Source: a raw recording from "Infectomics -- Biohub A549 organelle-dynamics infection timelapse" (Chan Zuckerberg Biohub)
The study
Live A549 human lung adenocarcinoma cells carrying a fluorescent organelle reporter and a viral-infection sensor are imaged in 3D over time on a label-free and light-sheet microscope, with or without virus. With this marker, 8 uninfected fields and 8 dengue fields (MOI 5) were filmed, to follow organelles during infection.

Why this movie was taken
It is one of the uninfected control fields; no virus or vehicle was added. Top panel: fluorescence, green = TOMM20 (mitochondria), magenta = mCherry sensor (infection reporter). From general knowledge, not the record, such sensors are anchored in the endoplasmic reticulum and move into the nucleus when cut by the viral protease. Bottom panel: label-free phase of the same field, one plane. 125 frames, 10 min apart, from 4 h to 24.67 h after the plate's other wells were infected (taking the archive's time as that of the first frame); 0.185 µm per pixel. Fluorescence is a projection that may not span the cells' whole depth, with gamma 0.7 and fixed contrast; the brightest parts can saturate. Bleaching, drift and focus are uncorrected. Fields of one well may overlap. The field was not chosen for any event.

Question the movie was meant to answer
Without virus, how do the mitochondria, the sensor signal and the cells' shape, position and number behave over about 21 h?

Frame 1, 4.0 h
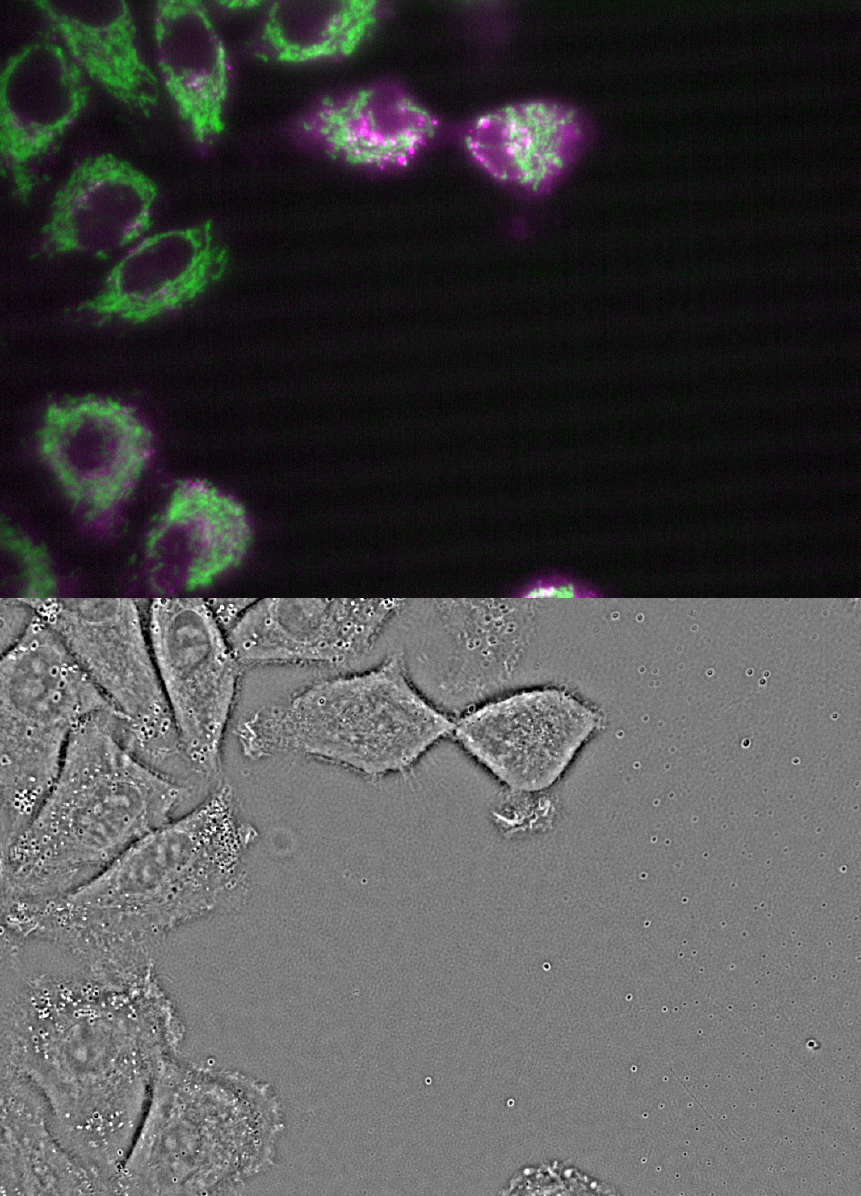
These A549 cells are epithelial-like tumour cells living at the edge of a loose island, with bare substrate beside them to spread, crawl and divide into. TOMM20, a receptor of the outer-membrane import complex, outlines the mitochondria, which normally move along microtubules while fusing and dividing. The mCherry sensor is probably tethered to the endoplasmic reticulum until a viral protease frees it to enter the nucleus. With no virus here, the film measures the baseline: how far mitochondria, sensor and cell behaviour drift on their own.

At the start the cells look healthy. In the spread island cells, mitochondria form a dense thread-like network around nuclei that stay dark in both channels, as expected for uncut sensor, and thin ruffled margins reach toward the free space. Phase-dense granules, probably lipid droplets or lysosomes, cluster near several nuclei.

Two compact cells ahead of the island meet at a narrow point, which suggests daughters of a recent division still joined by a bridge, though simple contact is possible. They carry far more sensor than their neighbours, including bright puncta, perhaps aggregates or lysosomal deposits. Uneven expression, plus their greater thickness, could explain this, so brightness alone cannot signify infection.

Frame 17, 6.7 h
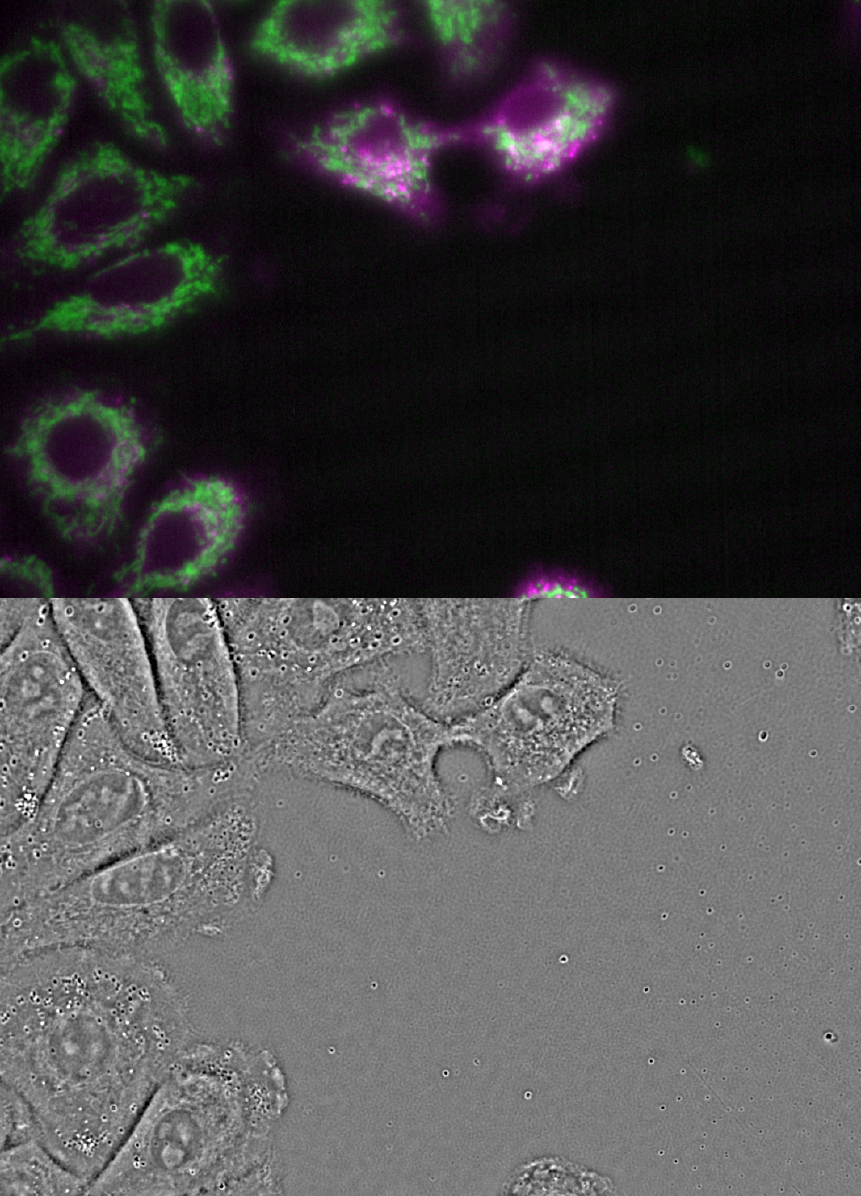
The paired cells are flattening onto the substrate while staying connected, as daughters do when they respread after division. Their phase-dark edges soften, nuclei with nucleoli come into view, and ruffles work the gap between them. They pull apart until, from 5.3 to 5.7 h, only a thin sensor-containing strand joins them, then draw close again and the link thickens. This back-and-forth suggests protrusion competing with actomyosin contraction. A lingering division bridge could form such a strand, but no midbody is resolved, and the later thickening fits a stretched cell contact at least as well.

In the outer cell, mitochondria and sensor puncta gather on one side of the nucleus, probably as its cytoskeleton repolarises. Diffuse sensor also overlies that nucleus; in a projection, this could be endoplasmic reticulum above or below it, so it does not show cleavage.

At the lower corner of the island, a cell cut by the field's border divides, probably. It is flat at 5.0 h and spherical by 5.2 h, blebs vigorously at 5.7 h as a contracting cortex does in cytokinesis, and leaves a smaller compact cell that turns angular by 6.3 h. Its sister would lie outside the view.

Other island cells keep thread-like mitochondria while their margins ruffle and shift modestly. A cell above the pair has brought its mitochondria into view and now touches or nearly touches the outer one. No death is seen.

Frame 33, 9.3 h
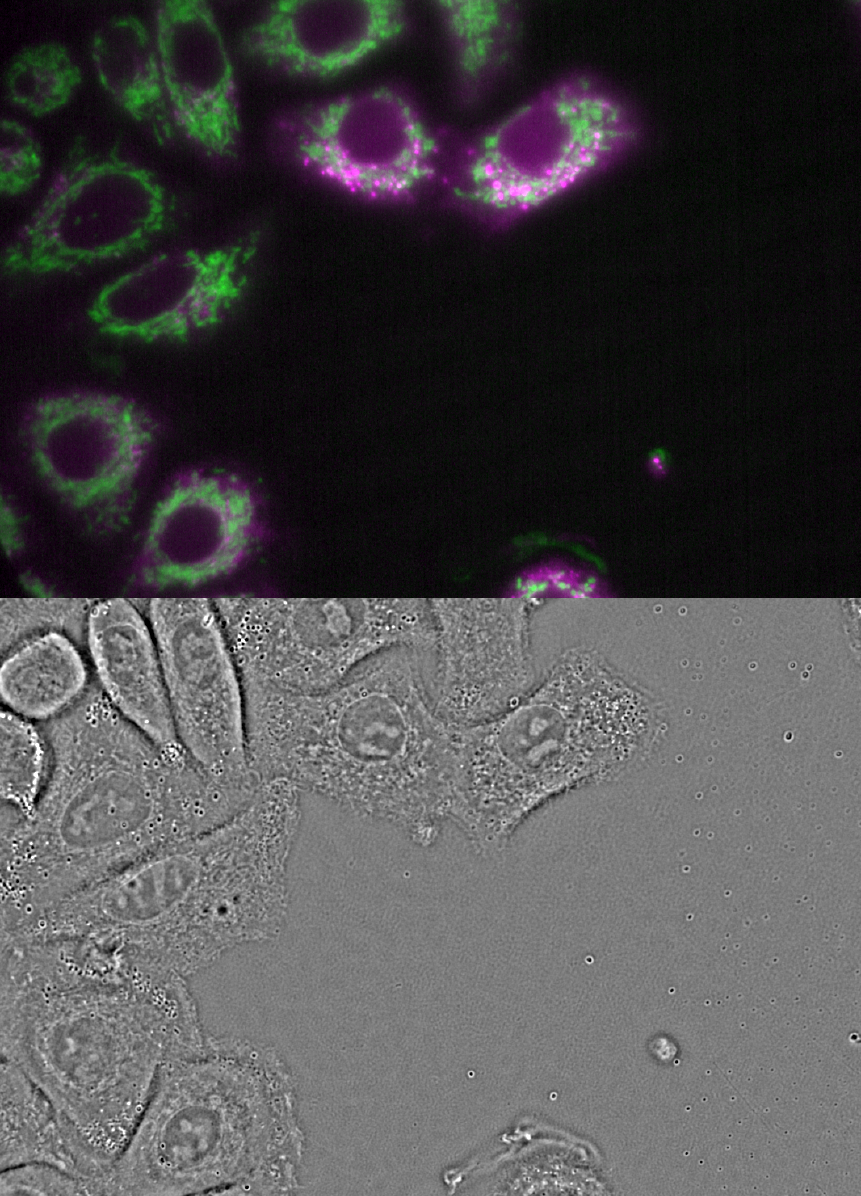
Two island cells divide, probably, within an hour of each other. Deep in the island, one of two elongated neighbours shortens at 8.0 h and rounds by 8.2–8.3 h, trailing retraction fibres, its mitochondria scattered and its nucleus no longer distinct. At 8.5 h a cell of little more than half that width stands in its place, with a second mass of mitochondria beyond it at the field's border. It re-elongates by 9 h around a re-formed nucleus, as a daughter would. At the far side of the island, another spread cell rounds up by 8.8 h, and two compact cells with separate mitochondrial masses occupy its place from 9.2 h. Both look like mitoses that partition mitochondria between daughters, though no chromosome plate or furrow is resolved.

The bright pair finishes respreading and joins the island's edge. By 7.5 h the gap between the two cells has closed, and by 8 h they are flat, share a broad contact and have nuclei with clear nucleoli. Their mitochondria and sensor puncta now curve around the nuclei, mostly facing the open space. Diffuse sensor fills both nuclear outlines more than in dimmer neighbours, at about a third of the surrounding cytoplasmic level; without virus, this probably reflects high expression, out-of-plane reticulum or some untethered sensor.

A leading-edge cell widens its lamella, while threads of mitochondria reach forward and draw back, probably along microtubules.

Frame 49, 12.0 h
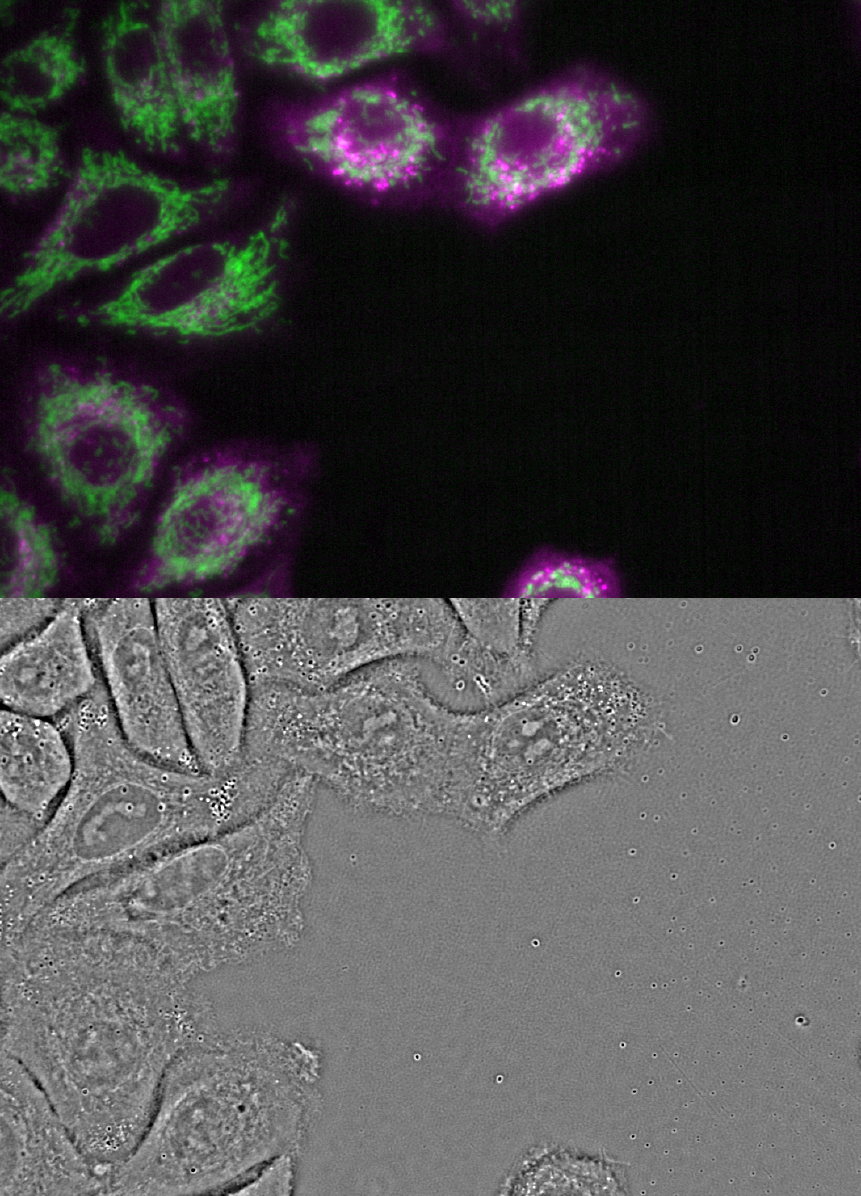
The two compact cells at the far side of the island respread without further division, which supports the mitosis reading. The upper one turns angular by 10.7 h; the lower stays rounded to about 11.5 h and turns angular by 12 h, though both remain thicker than the spread cells around them. Each now has its own open mitochondrial network, as daughters would when they rebuild adhesions and their interphase cytoskeleton.

Above the bright pair, a flat neighbour pulls back abruptly between 11.3 and 11.5 h. It leaves straight fibres radiating from a rounded edge at the field's border, and within 30 min it sends processes back along them. So sudden a retraction, with fibres left behind, suggests mitotic rounding and respreading rather than an ordinary withdrawal, but the cell body is outside the view and no division is seen.

The leading-edge cell drives its lamella forward, and its mitochondria lengthen into near-parallel threads pointing at the free edge, probably along microtubules oriented toward it. In the outermost of the two lower island cells, faint sensor extends into the lamella, consistent with reticulum following the spreading edge. Both lower cells also show mitochondrial threads across nuclei that looked clear at 9.3 h; mitochondria may lie above or below the nucleus, but a focus change could produce the same view.

The pair itself stays joined, with sensor still bright and punctate.

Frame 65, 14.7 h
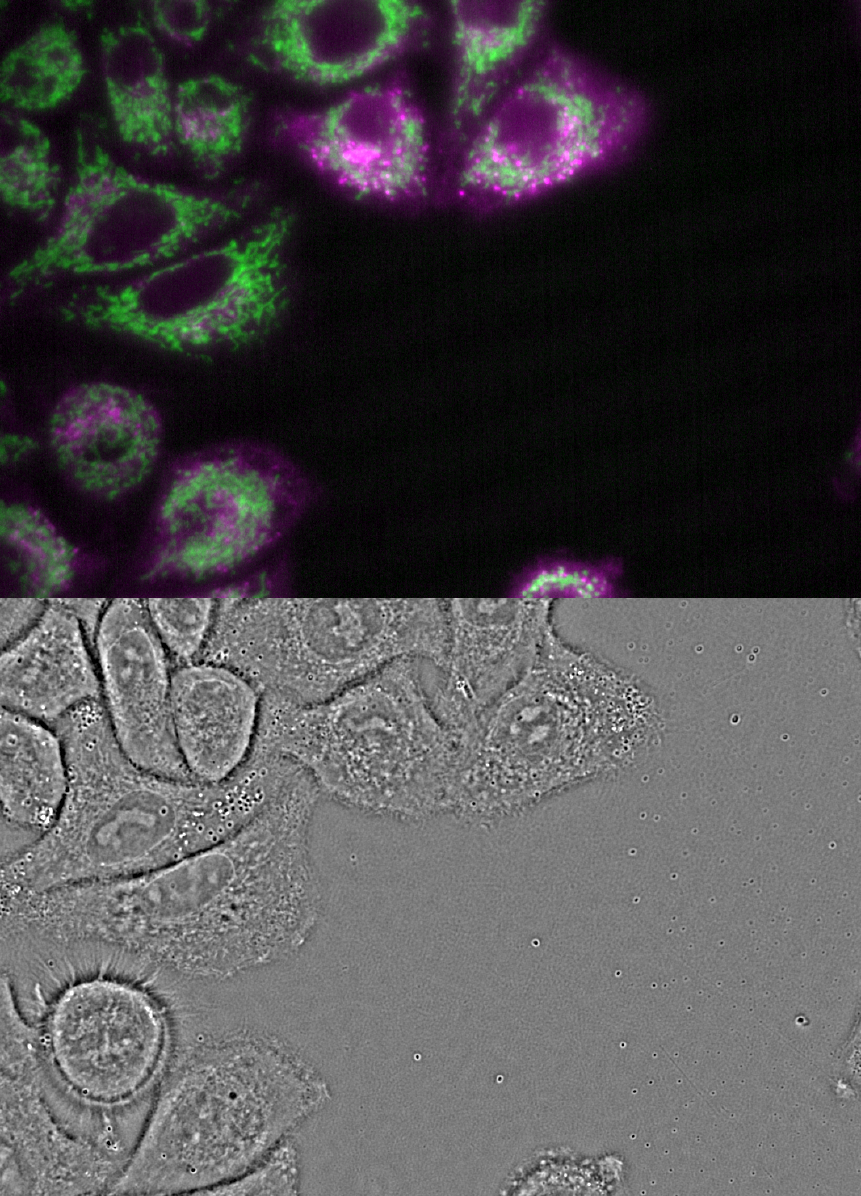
Two island cells enter division, with the steps unusually clear. The remaining elongated cell deep in the island is a smooth sphere by 13.8 h and is pinched by a cleavage furrow at 14.0 h. By 14.2 h two compact cells sit in its place, and by 14.7 h each has its own mitochondria, so it divided and partitioned its organelles.

The upper of the two lower island cells stays spread until 14.3 h, when its nuclear outline blurs and mitochondria cross it, then pulls in by 14.5 h and is spherical by 14.7 h. Retraction fibres radiate from it, marking adhesions it kept while its actomyosin cortex contracted. Shorter mitochondrial pieces are scattered through the cell, as in mitotic entry, when Drp1-driven fission typically breaks up the network, while its sensor puncta cluster in the upper half. No chromosome plate is certain. Its nucleus had looked clear again at 14.0–14.2 h, so the threads over it at 12 h were probably a focus or depth effect.

The neighbour above the bright pair spreads back as a more compact cell whose nucleus comes into view by about 13 h, and its mitochondria-filled process extends into the gap it had left. The leading-edge cell's parallel mitochondria become more tangled.

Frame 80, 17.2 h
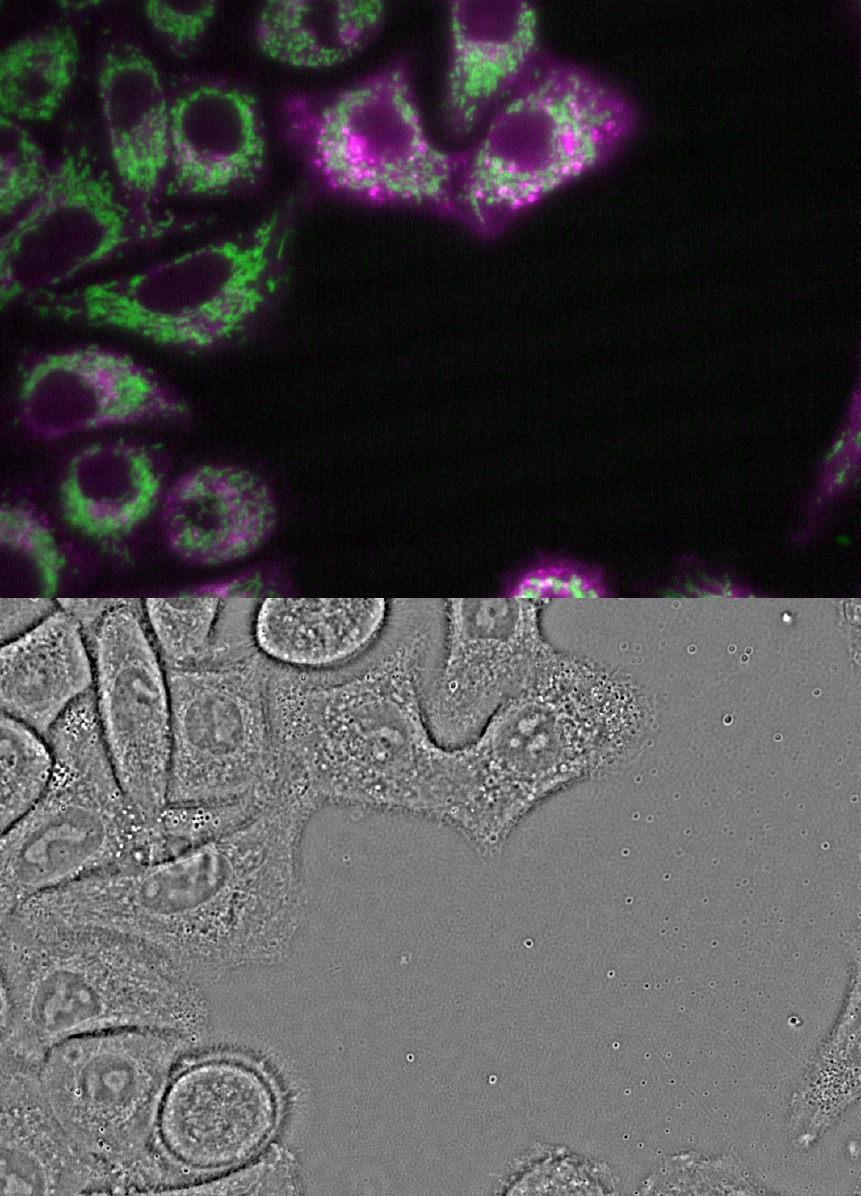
The rounded lower island cell completes division, which confirms that its rounding was mitotic. At 14.8 h two ragged, blebbing halves are separating, and by 15.0 h two daughters flank its former position. The upper is already spread, perhaps guided by the retraction fibres; the lower remains compact until about 15.5 h, then flattens by 16.3 h. As each reassembles its interphase cytoskeleton, mitochondria form a network around a clear nucleus. The upper daughter shows more punctate sensor from the start, having formed from the half of the mother where the puncta were clustered. By 16.5 h it holds about twice its sister's sensor signal but only slightly more TOMM20 signal, so division probably shares the sensor unevenly and contributes to cell-to-cell differences.

Their outer neighbour stays spread until 16.8 h, then rounds by 17.2 h with short, scattered mitochondria. A large cell above the bright pair rounds over the same interval. Both are probably entering mitosis, though neither has divided. One of the deeper daughters flattens into a polygonal cell.

The neighbour above the pair withdraws again, leaving a smooth concave margin by 15.5 h, while the pair stays joined. Their nuclear-region sensor shows no clear rise, and no death is seen.

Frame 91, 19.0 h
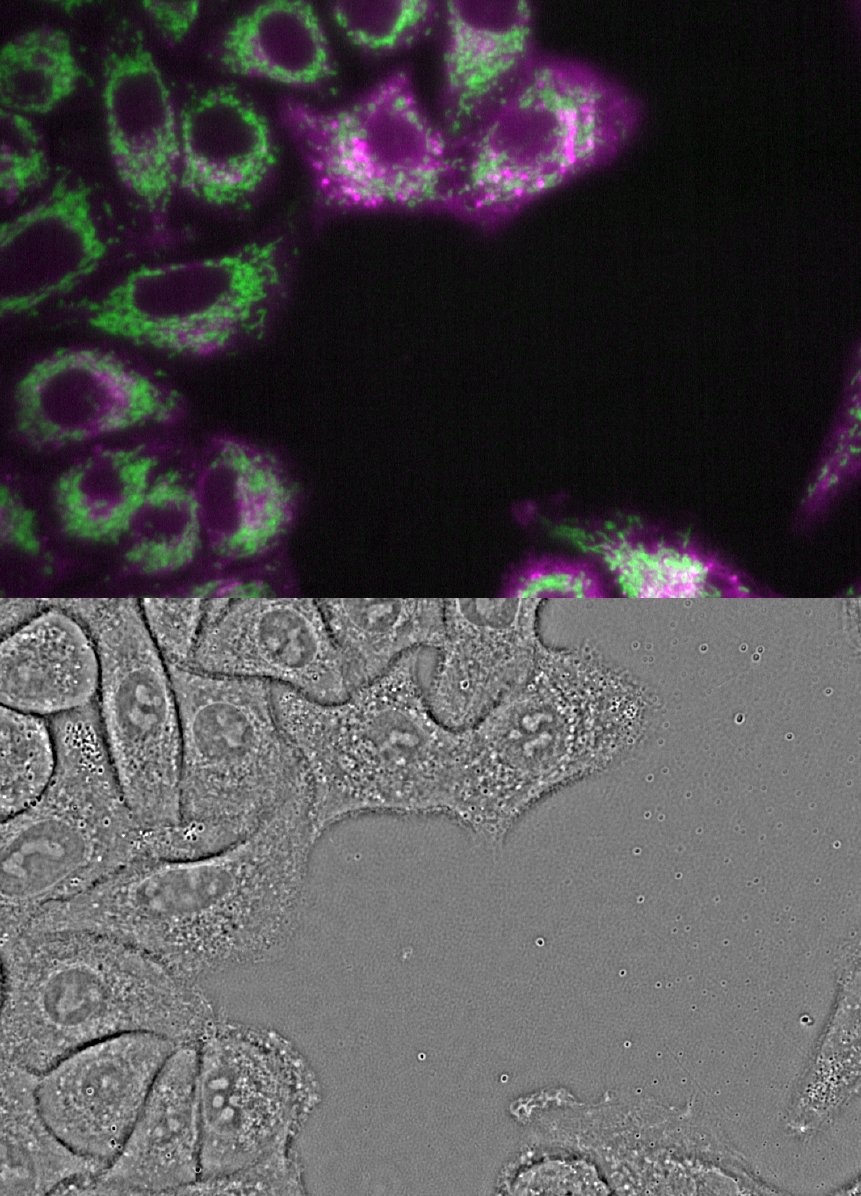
Both rounded cells complete division, with two halves visible in each by 17.3 h and separate daughters by 17.5 h, confirming that their rounding was mitotic. In the lower island, the two daughters lie side by side, each with its own mitochondria, and become flat with visible nucleoli by about 18.3–19 h. The inner daughter is squeezed into a wedge between neighbours, while the outer one ruffles toward bare substrate, so crowding probably shapes how each respreads. The outer daughter also shows more sensor, again consistent with uneven inheritance, though greater thickness could contribute. Above the bright pair, the other two daughters flatten into polygonal cells over a similar time, with mitochondria re-forming rings around clear nuclei.

A cell at the field's lower border advances a ruffled lamella into the free space. Its mitochondrial threads extend behind the leading margin, probably along microtubules, while faint sensor marks the ruffle itself.

The gap above the pair narrows by 19 h, as much because the pair's own concave margin advances as because the neighbour re-extends. The pair stays joined, with no clear nuclear rise in sensor despite shifting puncta.

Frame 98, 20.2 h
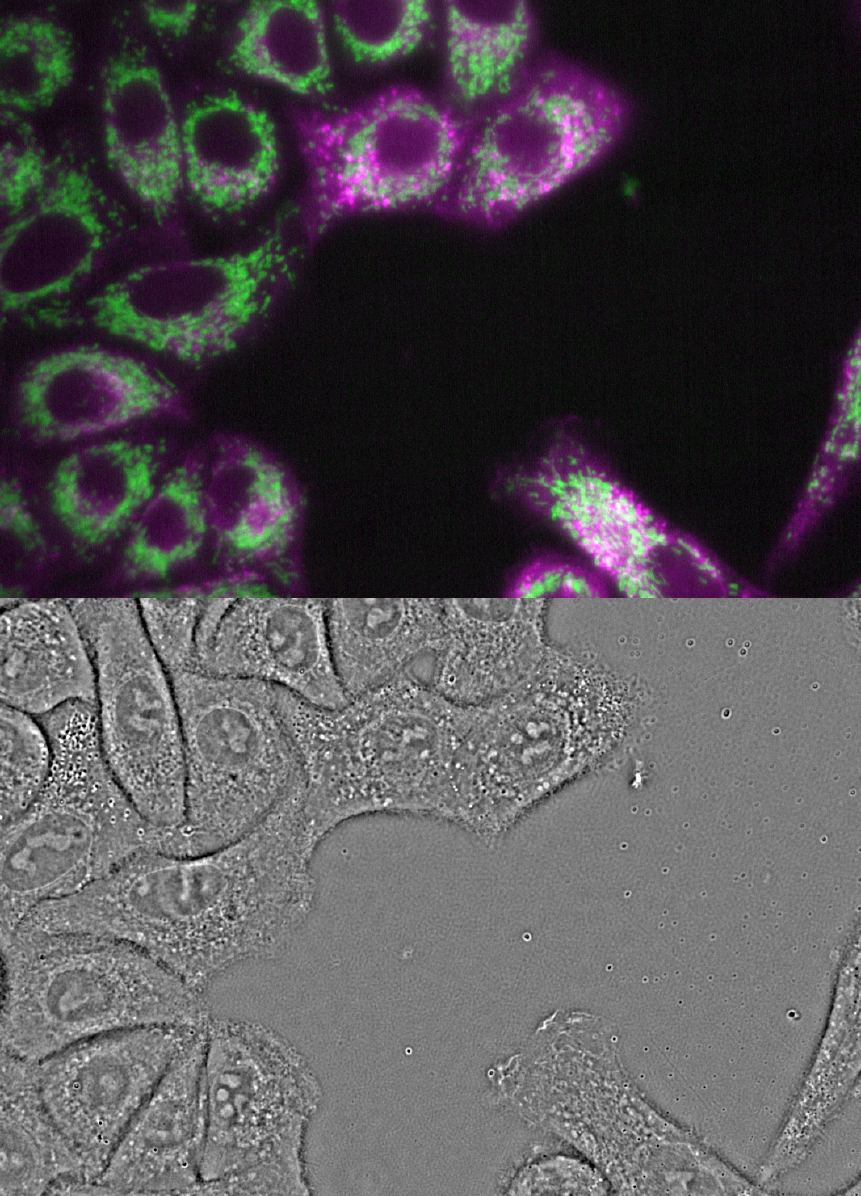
The cell at the lower border turns its spreading lamella into directed migration. Its ruffle first rises as a narrow lobe at 19.2–19.3 h, then broadens by 19.7 h into a fan-shaped front, probably driven by branched actin. The body follows and narrows behind it. Mitochondrial threads splay into the base of the fan and a dense mass packs between it and the nucleus, which comes into view at the rear by 20.2 h. That arrangement fits a polarised microtubule array and could supply ATP near the front, though neither is measured here. Faint sensor again reaches the ruffles.

A spindle-shaped cell on the far side of the free space extends its tapered tip toward this cell's rear, nearly touching it by 20.2 h.

Above the bright pair, the gap shrinks to a small remnant as the pair's margin keeps moving up against the neighbour, by several micrometres since 18.5 h. The lower-island daughters keep flattening, their mitochondria ringing clearer nuclei. The pair's sensor shows no clear nuclear rise, and no new division is seen.

